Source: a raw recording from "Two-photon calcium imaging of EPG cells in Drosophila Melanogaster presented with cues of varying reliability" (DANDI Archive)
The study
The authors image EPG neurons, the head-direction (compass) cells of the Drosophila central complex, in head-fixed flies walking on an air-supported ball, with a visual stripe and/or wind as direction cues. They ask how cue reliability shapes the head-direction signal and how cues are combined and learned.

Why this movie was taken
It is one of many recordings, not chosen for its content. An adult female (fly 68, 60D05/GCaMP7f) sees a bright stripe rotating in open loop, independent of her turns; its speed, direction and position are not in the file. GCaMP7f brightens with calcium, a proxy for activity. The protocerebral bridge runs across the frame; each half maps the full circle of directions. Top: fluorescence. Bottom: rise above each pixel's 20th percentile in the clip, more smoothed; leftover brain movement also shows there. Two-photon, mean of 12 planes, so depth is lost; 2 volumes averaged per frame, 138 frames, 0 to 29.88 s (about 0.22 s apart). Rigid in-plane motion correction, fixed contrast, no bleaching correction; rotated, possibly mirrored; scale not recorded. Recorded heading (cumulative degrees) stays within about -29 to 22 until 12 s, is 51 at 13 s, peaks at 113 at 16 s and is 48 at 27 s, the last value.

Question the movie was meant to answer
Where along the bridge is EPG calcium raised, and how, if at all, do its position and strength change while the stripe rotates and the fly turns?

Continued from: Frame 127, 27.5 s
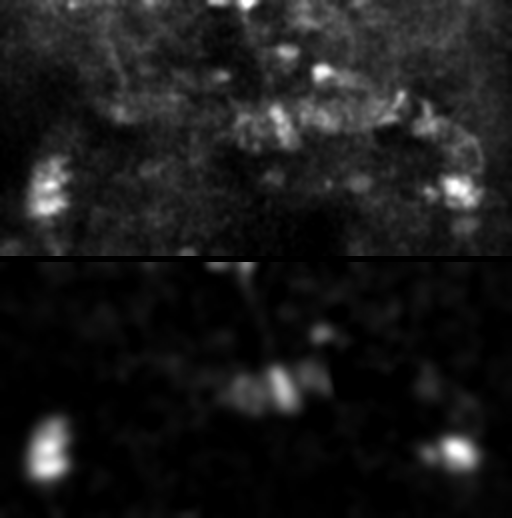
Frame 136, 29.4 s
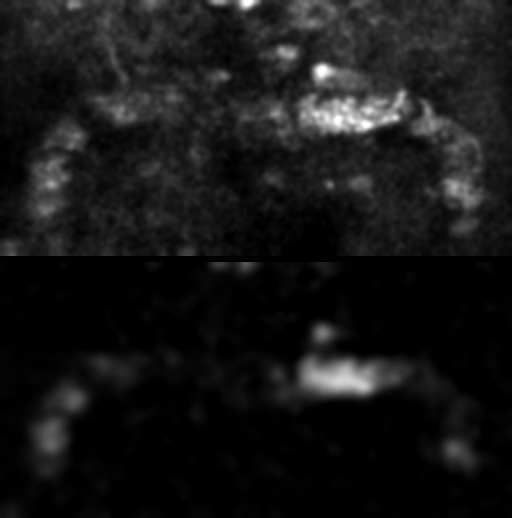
The compass leaves the wrap point, settles briefly on a compact bump, then widens it and rotates onward. By 28.4 s EPG calcium in the lower far arm and its match, the innermost patch opposite, has largely faded, probably through inhibition, while the midline strip, its outer neighbour and the opposite outer end stay bright. A broad glow beyond the neighbour at 27.9 s retracts almost at once with only a faint match opposite, so it is not a clear heading shift.

From 28.8 s the next glomerulus outward lights and strengthens. At 29.0 s a weak glow also spreads along nearly all of both halves, much as at 18.1 s, but by 29.2 s it has largely withdrawn and the old sites partly recover. Several sectors may be released for an instant, or the brain may have moved. By 29.4 s the strip is almost dark; opposite, the outer end fades as activity extends inward. Gain ahead and loss behind show rotation, not just GCaMP7f decay. The second copy weakens as it did at this stage of earlier circuits, probably because it crosses a dim glomerulus. The far arm's small rebound lacks a clear match, so it is weak evidence for a rival.

The sequence resembles 24.0–24.4 s, about 5 s earlier, supporting periodic stripe drive. Recorded heading ends at 27 s, so self-motion cannot be checked here.

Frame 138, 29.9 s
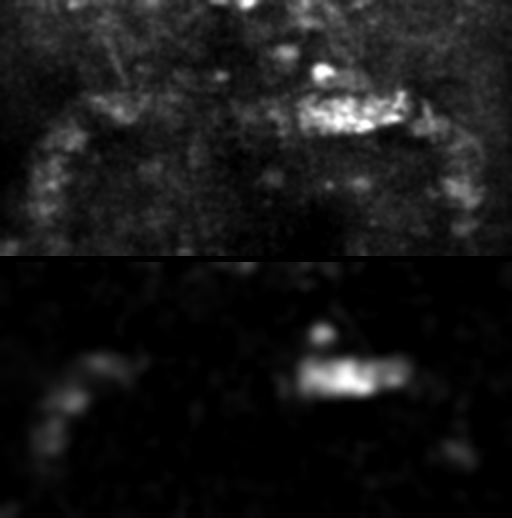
The compass ends the recording in mid-rotation, narrowing its bump as it moves on. In the brighter half, EPG calcium in the last traces of the midline strip disappears, while the broad band strengthens, including its leading segment next to the upper bend. In the other half, the outer end dims and the patch closer to the midline brightens by 29.9 s. Both copies therefore shift the same way, though the second remains weaker. A spot beyond the bridge also brightens, so brain movement may exaggerate the overall gain, but not the opposite changes at the two ends of the bump.

The lower far arm flares at 29.7 s and fades by 29.9 s, without a clear match opposite. It is still weak evidence for a rival heading, and inhibition may simply have quenched it.

This stage follows a similar one near 24.4 s by about 5.5 s. Over the clip, the recurring one-way circuits, despite changing recorded heading, best fit a compass paced mainly by the stripe, though its unrecorded position leaves this unproven.

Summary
EPG neurons hold the fly's heading estimate as a bump of activity on the ellipsoid-body ring, copied into both bridge halves. Known recurrent excitation and inhibition keep it localized; visual and self-motion inputs move it. Here, GCaMP7f marked matching sites in the two halves, and the bump repeatedly travelled one way: outward from the midline in the brighter half, inward from the outer end in the other.

It swept through mid-bridge glomeruli at about 1.3–2.6, 6.8–8.1, 12.9–13.7, 18.1–19.4 and 24.2–25.1 s. The third sweep began irregularly: the far arm lit first, so competition or a brief backward step is possible. The bump returned to the midline strip and opposite outer end at about 4.2, 9.8, 15.7, 21.2 and 27.2 s. The first two returns were jumps in which the lower far arm stayed dark, so their route is unknown; the later three crossed the wrap point through it. Fading old sites probably combine inhibition with slow GCaMP7f decay.

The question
The movie answers it partly. It shows clearly where calcium is raised: at 0.0 s in one outer end and near the opposite midline, at 25.1 s in the middle of both halves and the upper far arm, and at 29.9 s between these arrangements. Position circulates about every 5.7 s (5.5–6.0 s between returns), with pauses near the midline strip and faster sweeps between. Summed over the bridge, the rise is lowest at the start (the first frame includes brain movement) and near 4.6–6 s, and about 2.5 times stronger at 25.3–26.4 s, partly because some glomeruli are brighter than others.

The movie does not prove the cause, but the stripe is favoured. Between returns recorded heading changed by roughly +25, +100, -25 and -25°, yet the intervals stayed within about half a second of each other; a fully integrated 100° turn should have changed one by about 1.6 s. In another recording of this fly with an open-loop stripe, the bump made nearly a whole circuit, at a slower pace of about 16 s, while heading stayed within about 2° (3–17 s). Stripe position is unrecorded, and a smaller self-motion effect remains possible.

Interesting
1. The crossing changed from jumps (4.1, 9.6 s) to passage through the far arm (from 15 s). Plastic ring-neuron synapses may have adjusted the visual map, or the fly's state changed. But in the slower recording of this fly the bump also hurried through this sector, so a fixed cause is as likely, such as a stretch of display without a stripe. In other work a 270° arena makes the stripe hop a 90° gap (PMC5328262); the display here is not described. Confidence is low with five crossings. Logging stripe position, with and without blocked plasticity, would test this.

2. The far arm activated early, ahead of intermediate glomeruli, at 12.4–12.9 and 18.1 s. A distant sector may briefly compete before inhibition silences it. Confidence is moderate at 12.9 s, where the other half shows a faint match, but a quick backward step is an alternative. It is low for the flares at 22.2 and 23.6 s, whose match is slight, and at 29.7 s, which lacks a clear one. Faster ring imaging, or weakening inhibition, could show whether two bumps coexist.

3. The two copies differ in strength according to where the bump lies. The dimmer half carries about 30% of the signal whenever the bump is near the inner bridge of the brighter half, but slightly over half when it sits at the strip and opposite outer end, in every circuit. This points to glomerular indicator level or sampling rather than changing side-specific input. A calcium-insensitive reference marker would settle it.

